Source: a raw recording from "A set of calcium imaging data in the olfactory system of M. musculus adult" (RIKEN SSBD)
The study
In vivo two-photon GCaMP imaging of sensory neurons, their axon terminals in olfactory bulb glomeruli, and mitral/tufted cells, comparing activity during nasal airflow and during odors at several dilutions.

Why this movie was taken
It is one trial of a concentration series with valeraldehyde and benzaldehyde; this one is valeraldehyde 1:2700 (read from the file label). A living, tracheotomized mouse expresses GCaMP3 (brighter when calcium rises) in mitral/tufted cells; that these are dendrites in glomeruli is inferred. Artificial sniffing, one cycle per 0.6 s (inferred). Odor timing was not recorded; onset near 55 s is an estimate. Both panels show the same 509 x 24 um strip, 0.66 um per pixel. Top: fluorescence in gray. Bottom: dF/F against the 48-53 s mean, blurred: black no change, red +30%, yellow +80%, white +150% or more, blue -25%, cyan -50%. 207 frames, 0.106 s apart, each the mean of 3 scans, covering 48.0-69.8 s of a 73 s recording. No motion or bleaching correction, so tissue movement can mimic signal changes. The recording was not chosen for what it shows and may be uneventful.

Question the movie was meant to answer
Does fluorescence in the strip change around or after the estimated odor time, where, and does it follow the sniff cycle?

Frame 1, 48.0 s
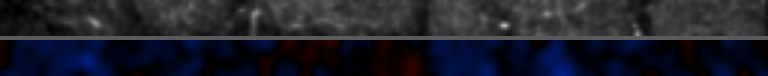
Mitral and tufted cells, the output neurons of the olfactory bulb, are at or near their pre-odor baseline here, running on whatever drive the artificial sniff supplies. The textured GCaMP3 neuropil, broken by dark gaps, fits tufts of their apical dendrites packed into several neighbouring glomeruli, with the gaps probably being glomerular borders or blood vessels. The few bright spots and one short bright stalk could be thicker dendrites or small cell bodies.

From other work, each glomerulus collects axons of sensory neurons carrying one receptor type. Those axons release glutamate onto the tufts, calcium enters the dendrites, and periglomerular and short-axon cells restrain the response. Airflow alone can drive some sensory neurons, which are mechanosensitive, so these dendrites may already carry a sniff rhythm. The trial asks whether dilute valeraldehyde adds to, reshapes or suppresses that activity, and in which glomeruli.

In this frame calcium sits slightly below the 48-53 s mean in much of the strip, while a group of dendrites in the middle sits slightly above it. Different glomeruli could be at different points of their sniff-locked cycles, but noise or tissue movement would look similar, and one frame cannot show rhythm.

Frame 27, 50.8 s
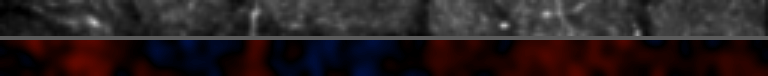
Still before the estimated odor time, airflow alone is already driving the mitral/tufted dendrites on every sniff. Calcium at the near end rises and falls by about 6% with a period of 0.60 s, peaking near 48.9, 49.6, 50.1 and 50.8 s, and the tufts around the branching dendrites follow it by 4-5%. The tufts before the central gap swing by only about 2% and in nearly opposite phase, high near 49.8 and 50.5 s when the others are low. Each group keeps one phase across its whole territory and changes at its border.

This supports glomeruli at different sniff phases, as expected if receptor types differ in airflow sensitivity and local inhibition shapes the timing. In other work about half of glomeruli received airflow-driven sensory input, and mitral dendrites in about 80% followed it (PMC13116878). The short stalk brightens with the near end rather than with its neighbours, so it probably belongs to another cell group. Tissue movement explains this poorly: landmarks shift by only about 0.1 µm and the compact bright spot beyond the central gap keeps its brightness. This rhythm is the background an odor response must change.

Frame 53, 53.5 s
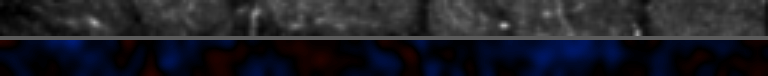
The mitral/tufted dendrites continue their airflow-driven rhythm, with no odor response yet. The near end keeps swinging every sniff, between about -7 to -9% and +5 to +9%, and the tufts around the branching dendrites move with it.

The glomerulus just beyond the central gap also peaks once per sniff, usually at 3-6%, with a slightly larger peak of about 9% at 52.6 s and another of about 7% at 53.0-53.1 s, before returning to baseline by 53.5 s. The rise fills the tufts on one side of the gap and stops there, as expected for mitral and tufted cells sharing one glomerulus. It is only a little above the neighbouring peaks, so it is better read as a strong sniff response than as a separate burst. Cells sharing a glomerulus can also excite one another through gap junctions and shared glutamate, which could make individual sniffs vary.

The low state at 53.5 s, about four and a half cycles after the high at 50.8 s, fits the same rhythm. A short rise of this size cannot count as an odor response.

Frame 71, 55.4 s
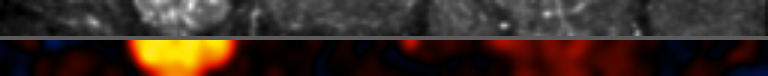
One glomerulus is now strongly driven, very probably by the first valeraldehyde-laden sniff. Its mitral and tufted dendrites are at baseline at 55.2 s, about 10% above it at 55.3 s and roughly 70% above it at 55.4 s, with 85% in the hottest part, far beyond the airflow-driven swings. Calcium fills a rounded territory about 65 µm wide and stops at its border, while the neighbouring bright stalk stays in place and hardly changes. That argues against tissue movement and fits sensory axons of one receptor type releasing glutamate onto a shared tuft, with calcium entering through glutamate receptors and voltage-gated channels.

Beyond the central gap, the tufts around the branching dendrites rise to about 10%, up from a sniff trough of -6%. This is above their usual 4-6% peaks, so a weak odor contribution is likely. The second glomerulus and the tufts before the gap are still near baseline. The second glomerulus made two ordinary sniff-sized swings of 4-7% between 53.8 and 54.5 s. The timing matches the estimated odor onset, and the rapid rise within one sniff fits odor arriving with an inhalation.

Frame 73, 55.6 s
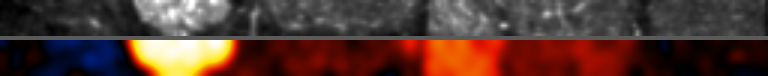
A second glomerulus has now joined the response, about 0.1 s after the first and within the same sniff. Its mitral/tufted tufts, just beyond the central gap, are near baseline at 55.4 s, about 20% above it at 55.5 s and just over 40% at 55.6 s, several times their airflow-driven peaks. The sharp edge against the tufts around the branching dendrites, which have risen to about 16-17%, suggests those belong to a different, more weakly driven glomerulus. The delay may reflect receptors that bind valeraldehyde less tightly, or early inhibition.

The tufts before the central gap are also starting to rise, reaching about 10% at 55.6 s. Their sniff peaks came later than their neighbours' before odor, so they may again be following with their own delay.

The first glomerulus climbs to about 115% on average and 140% in its core without widening. The near end sits about 6% down, no lower than its ordinary sniff troughs, so suppression there cannot be judged from this moment.

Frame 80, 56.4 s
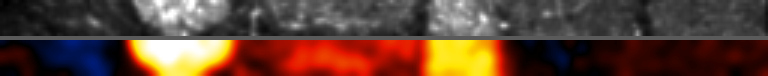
Valeraldehyde drive is building in the second glomerulus while the first stays strongly active. Calcium in the second glomerulus's tufts reaches about 50% above baseline at 55.7 s, sags to about 40% at 55.8 s, then climbs to 75-95% at 56.0-56.2 s. This second step comes about 0.5 s after the first, so the next odor-laden sniff probably adds glutamate before the first calcium rise has cleared. In other work GCaMP3 took up to three sniffs to reach its peak in these dendrites (PMC4429559), so sensor summation probably contributes. The core of the first glomerulus touches the display limit, hiding part of its peaks.

The tufts between the stalk and the central gap begin a third, weaker response. They reach 23% at 55.7 s, fall to 8% at 56.1 s and reach 26% at 56.4 s, one sniff apart and nearly opposite in phase to the second glomerulus. A spread of light from the strong neighbours would follow their phase, so these tufts probably have their own drive.

The near end, which peaked at about 5% on most sniffs before odor, now only reaches -1% at 56.1 s. That favours weak suppression, probably through short-axon or periglomerular cells.

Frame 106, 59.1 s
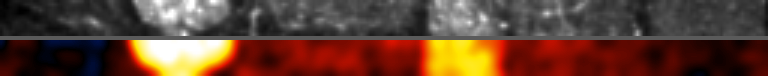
Both strongly responding glomeruli now fire anew with every sniff, on a sustained rise that is slowly shrinking. The second peaks at 99, 97, 88, 77 and 74% from 56.8 to 59.1 s, falling to 61, 55, 45 and 41% in the troughs between. The first pulses in step, its peaks easing from about 128% to 113% and its troughs from 105% to 83%. The near-steady decline fits sensory adaptation or growing inhibition; neither spreads past its border.

The tufts before the central gap are a third responder. Their calcium now averages about 25-28% above baseline, never falling below about 13%, with peaks of 33-41% when the two strong glomeruli are in their troughs. The tufts around the branching dendrites respond weakly, averaging about 9% with peaks of 14-20%.

The near end keeps its rhythm but is shifted down: its peaks only reach about 0%, its troughs deepen to -7 to -11%, and its average is about 5% below the pre-odor level. That fits sustained lateral inhibition; in other work stronger excitation of some mitral/tufted glomeruli accompanied stronger suppression of others (PMC11908152).

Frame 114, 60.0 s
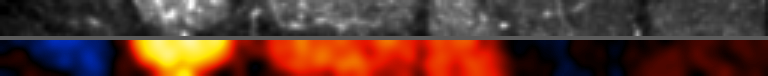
The responding glomeruli complete another one and a half sniff cycles, each sniff renewing their drive. The second falls from about 74% above baseline at 59.1 s to 36% at 59.4 s, returns to 66% at 59.7 s and drops to 34% at 60.0 s. The first moves with it, averaging about 113% and 108% at the peaks and 82% and 74% at the troughs. Sensory glutamate release probably ends between inhalations, letting inhibition and calcium clearance pull the signal down. The fall is not too fast for the sensor: decay constants near 0.15 s from high calcium are reported for GCaMP3 (PMC4429559).

The tufts before the central gap pulse in the opposite phase, reaching 31% at 59.4 s and 37% at 60.0 s and falling to about 15% between. The branching-dendrite tufts peak with or just ahead of the two strong glomeruli. The near end stays shifted down, from -2% at its peak to about -9% at its troughs, so its suppression continues. Every territory keeps its own phase up to its border, which fits differently timed glomerular circuits better than tissue movement.

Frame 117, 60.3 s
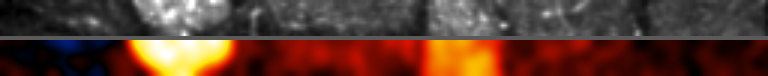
The next sniff renews drive in both strongly valeraldehyde-responsive glomeruli. Mitral/tufted calcium reaches its trough at 60.0-60.1 s, about 0.6 s after the 59.4 s trough, then climbs in both: the second glomerulus goes from about 27% to 57% above baseline by 60.3 s, and the first from about 75% to 104%. A rise over about 0.2 s is within GCaMP3's reach, so fresh sensory glutamate is the likely cause. Their borders stay fixed.

The other groups keep their own timing. The tufts around the branching dendrites rise from about 0 to 14% by 60.2 s, roughly 0.1 s ahead of the second glomerulus, while the tufts before the central gap fall from 37% to 16%. The near end recovers from -11% to -1%, still short of its pre-odor peaks. Ordered, territory-wide delays like these fit different sniff phases, set by receptor sensitivity and by local inhibition. A repeated shift in imaged depth is a weaker explanation, because it should also make fixed bright structures pulse, and the compact spot beside the second glomerulus scarcely does.

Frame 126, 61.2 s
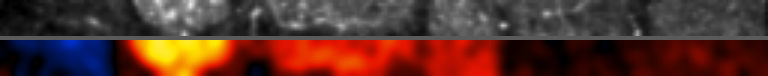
Valeraldehyde drive persists and goes through another full, weaker sniff cycle. Calcium in the second glomerulus's tufts falls from about 57% above baseline at 60.3 s to 30% by 60.6-60.7 s, returns to 52% at 60.9 s and drops to 24% by 61.2 s. The first follows, from about 104% to 66%, 94% and 62%. Comparing like phases, both have lost a little with each cycle since 59.1 s, which fits receptor adaptation or growing inhibition. The falls need no cause beyond calcium clearance and sensor decay between inhalations.

The tufts before the central gap swing oppositely, to 24% at 60.6 s, 11% at 60.9 s and 29% at 61.2 s, and stay above baseline even at their low phase. Beaded dendrites along their lower edge stand out at each peak, as expected if calcium rises in thicker dendrites. Sustained elevation and pulsing together make these tufts a third, weaker responder.

The near end peaks at about 3% at 60.9 s, then returns to -9%, so its suppression may be easing slightly.

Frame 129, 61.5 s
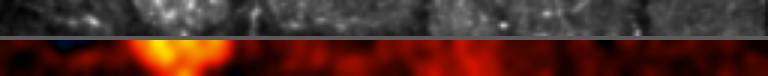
Valeraldehyde drive now seems to be failing: the responding glomeruli miss the rebound expected about 0.6 s after the 60.9 s peak. Calcium in the second glomerulus's tufts stays at 23-25% above baseline through 61.4 s and is 20% at 61.5 s instead of returning to about 50%. The first rises only from 62% to 70% at 61.3 s, then falls to about 50%, with a core near 70%, its lowest level since the early rise.

The sniffs themselves probably continue, because the other groups complete their usual swing: the tufts before the central gap fall from 29% to 12%, and the tufts around the branching dendrites rise and fall again. The lost rebound is therefore best explained by less sensory glutamate, with odor delivery probably ended and residual calcium decaying. Abrupt adaptation or inhibition remains possible.

At the same time the near end swings from -9% up to 7%, its highest level since before the odor. Inhibition onto these dendrites appears to lift as the strong glomeruli fall silent, which strengthens the suppression reading.

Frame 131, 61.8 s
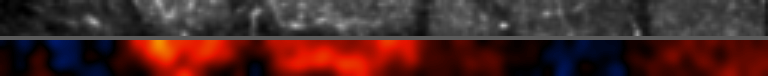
Valeraldehyde drive to both strongly responsive glomeruli has probably stopped, and their mitral/tufted dendrites are clearing calcium. The first falls from about 50% to 30% above baseline, with a core near 40%, and the second from 20% to 8%. At the matching phase of the previous cycle, 61.2 s, they stood near 62% and 24%, so both have at least halved in one sniff. That pace fits calcium clearance and GCaMP3 decay without renewed glutamate release, though adaptation or inhibition could also contribute.

The tufts between the stalk and the central gap climb from 12% to 25%, on schedule 0.6 s after their 61.2 s peak. They therefore still follow the sniff, probably through airflow drive plus the remainder of their odor response. Their phase is the reverse of the near end and the branching-dendrite tufts, as it was before odor. The near end dips only to about -3%, shallower than its troughs of -7 to -11% during odor, so its suppression is lifting. At the far end of the strip, the tufts past the second dark gap rise from about 6% to 11%, possibly released as well.

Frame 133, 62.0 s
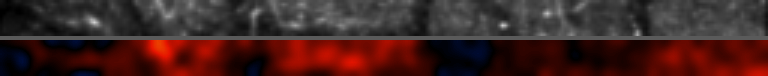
The valeraldehyde response is nearly over in the two strong glomeruli, whose mitral/tufted dendrites lose most of their remaining calcium signal with no renewal. The first falls from about 30% to 18% above baseline, leaving a small core near 28%, and the second from 8% to baseline. In earlier cycles this phase brought a rebound, so a second missed rebound strengthens the reading that sensory drive has stopped, though odor timing remains unrecorded.

Two other groups move the opposite way. The tufts at the far end of the strip reach about 14%, roughly twice their level while odor drive was strong, and the near end returns to about 4%. Release from lateral inhibition could produce both. Mitral/tufted cells that prefer falling odor concentration are also known in mouse (PMC6397952), so an OFF-type response is possible.

The tufts before the central gap drop from 25% to 17% in their usual sniff phase but stay clearly above their pre-odor mean, so their response is fading more slowly than the two strong ones.

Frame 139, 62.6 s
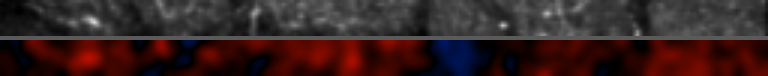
The valeraldehyde response has essentially ended in the two strong glomeruli. In the first, mitral/tufted calcium falls to about 5% above baseline, with its core near 10%. Since 61.4 s its decline fits an exponential of about half a second, as expected for calcium clearance and GCaMP3 decay without new glutamate release. The second glomerulus stays at baseline until 62.3 s, then dips to about 6% below it at 62.5 s, still within the range of pre-odor swings.

The near end now overshoots. Its sniff peak reaches about 13% at 62.1-62.2 s, twice its usual pre-odor peak, its trough at 62.4 s is only about 1%, and it is rising again to 10% at 62.6 s. A region held down during odor and raised just after it fits release from inhibition, probably through short-axon or periglomerular cells whose drive has gone, with rebound excitability as an alternative.

Before the central gap, the tufts keep their 0.6 s rhythm, at 7% at 62.2 s and 20% at 62.4 s. Their average is still well above the pre-odor level, so this response outlasts the others.

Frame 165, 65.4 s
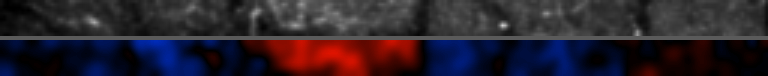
Both strong valeraldehyde responders enter a post-odor undershoot, with mitral/tufted calcium below its pre-odor mean. In the first, the last elevation is gone by 63.0 s; from about 63.6 s the part of its territory toward the near end stays about 8-11% down, while the rest sits near baseline. The second slides to about 10% down at 64.8-64.9 s and is 7% down at 65.4 s.

Their sniff rhythm also flattens, from about 2.4% before odor to 1% or less, while the near end and branching-dendrite tufts keep swinging at full size. Losing both baseline and rhythm suggests that airflow drive to these glomeruli is reduced, as expected if their sensory neurons have adapted or local inhibition lingers.

The near-end overshoot fades, its peaks dropping from 12% at 62.7 s to 11, 7 and then 4% by 65.1 s. The tufts before the central gap remain raised by about 7-12% on average, with sniff peaks of 13-18% and troughs of 2-6%. That swing is more than twice its pre-odor size, so the third glomerulus stays more responsive to airflow after odor.

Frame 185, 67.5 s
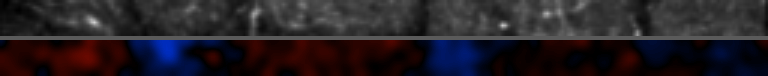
The post-odor undershoot persists in both strong valeraldehyde responders, about 6 s after drive began to fail. Mitral/tufted calcium in the near-end part of the first glomerulus stays about 8-11% below the pre-odor mean and the second about 5-11% below it. Neither shows a clear sniff rhythm, even when the tissue around them peaks at 65.7 and 67.5 s. Adapted sensory neurons passing on less airflow drive would explain both the dip and the missing rhythm. In other work a 30 s odor exposure reduced later glomerular responses mainly through the sensory periphery (PMC4585128). Lingering inhibition remains possible.

Focus drift is a weaker explanation: the compact spot beside the second glomerulus keeps its brightness, and the near end and branching-dendrite tufts swing at their pre-odor size. A trial with weaker valeraldehyde shows the first glomerulus dimming again after its response.

The tufts before the central gap still cycle, reaching 17-21% at 65.4, 66.0 and 66.6 s and 16% at 67.2 s, and 4-7% between, with the near end moving oppositely. Their enhanced airflow response therefore continues without odor, and no new response appears.

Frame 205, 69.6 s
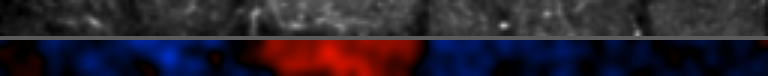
The mitral/tufted dendrites of both strong valeraldehyde responders are still below their pre-odor mean about 8 s after drive began to fail. The near-end part of the first stays about 8-12% down. The second reaches 12% down at 68.0 s and is 7% down at 69.6 s, with no clear recovery. Both remain nearly without sniff rhythm, while their neighbours keep pulsing. A plateau confined to the two strongest responders fits sensory adaptation or lingering inhibition. Bleaching or a slow focus shift should also have changed the neighbours, whose averages and swings match their pre-odor values.

The tufts before the central gap keep cycling once per sniff, from about 4% in the troughs to 14-17% at 67.8 and 69.6 s. Their average is still about 9% above the pre-odor level and their swing about three times its earlier size, so they carry a long after-effect of the odor rather than a movement rhythm. The near end and the branching-dendrite tufts move oppositely, as they did before odor.

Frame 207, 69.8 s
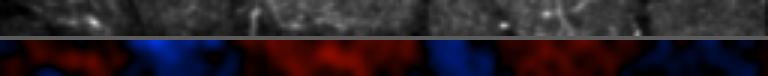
The two strong valeraldehyde responders end the recorded stretch still below their pre-odor mean, and no new drive appears. As the airflow-driven cycle turns, the near end goes from about 5% below its pre-odor mean at 69.6 s to 5% above it at 69.8 s, and the branching-dendrite tufts from -4% to 6%. The second glomerulus stays about 7% down and the near-end part of the first about 10% down, hardly joining the swing.

Dips and a lost rhythm confined to these territories fit adapted sensory input or lingering inhibition. Uniform bleaching is unlikely, since neighbours still rise above their mean; a local focus change is not excluded but would have to spare the tissue on both sides.

The tufts before the central gap fall from 17% to 9% in 0.2 s, opposite to the regions that brighten, as they did on a smaller scale before the odor. Their continued elevation and enlarged sniff rhythm show that the third responder has not returned to its pre-odor state either.

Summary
Mitral and tufted cells gather sensory input in glomerular tufts, each fed by axons of one receptor type and restrained by local interneurons. Before the estimated odor time, airflow alone drove a weak calcium rhythm of 0.60 s, about 6% at the near end and 2-5% in most other tufts, with the tufts before the central gap nearly opposite in phase.

Between 55.3 and 55.4 s, calcium in one glomerulus rose to about 70%, probably as valeraldehyde arrived. A second followed 0.1 s later and reached 95-99% by 56.2-56.8 s. The tufts before the gap responded third, averaging about 25% above baseline, and the branching-dendrite tufts weakly, about 9%. The near end fell about 5%. The two strong responders pulsed with every sniff while slowly declining.

From 61.3 s the rebounds failed and calcium decayed with a time constant of 0.3-0.5 s, probably because sensory glutamate release stopped. The near end then overshot to 13%. Both strong glomeruli settled about 7-10% below the pre-odor mean through 69.8 s, while the tufts before the gap stayed about 10% above theirs.

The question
Yes. Fluorescence changes near the estimated odor time: two bordered glomeruli brighten strongly from 55.3-55.6 s, the tufts before the gap and the branching-dendrite tufts rise less, and the near end dims. The same two glomeruli also respond to weaker valeraldehyde in another trial, although the onset time remains an estimate.

The signal follows the sniff cycle before, during and after odor. The period is 0.60 s throughout, phase is uniform within each territory and changes at its border, a compact bright spot scarcely pulses, and landmarks shift by only about 0.1 µm. Movement is therefore a poor explanation, though depth motion was not measured directly. During odor the two strong glomeruli pulse by about 14-18% either side of their mean. The pulses fall no faster than the final decay, so they need no movement. Display saturation hides some early peaks in the core of the first glomerulus.

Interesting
1. After odor, both strong glomeruli dim and almost lose their airflow rhythm, from about 2.4% to 1% or less, while neighbours keep theirs. Adapted sensory neurons or lingering inhibition could explain it. Confidence is moderate to high for the effect, since the first glomerulus also dims after its response to weaker valeraldehyde, and low for the cause. Imaging sensory terminals, longer recordings and GABA blockers would test it.

2. The near end is held down during odor and overshoots for about 2 s afterward, and a similar dip and overshoot appear in the weaker valeraldehyde trial. Lateral inhibition followed by release fits. Confidence is moderate for the pattern and low for the circuit. Silencing short-axon or periglomerular cells would test it.

3. Odor shifts sniff timing: the first glomerulus and the branching-dendrite tufts peak about 55-65 ms earlier in the cycle, whereas the second keeps its phase. In other work stronger odor shortens mitral/tufted response latency (PMC6306510). Confidence is moderate, because the shift is shorter than one frame interval and rests on eight cycles. Faster imaging over several dilutions would test it.

4. The tufts before the gap keep an airflow rhythm about three times its pre-odor size for at least 8 s. This could be a lasting change in excitability or inhibition. Confidence is moderate for the effect and low for the cause, since the weaker valeraldehyde trial did not show it. Repeated trials with blanks would test it.

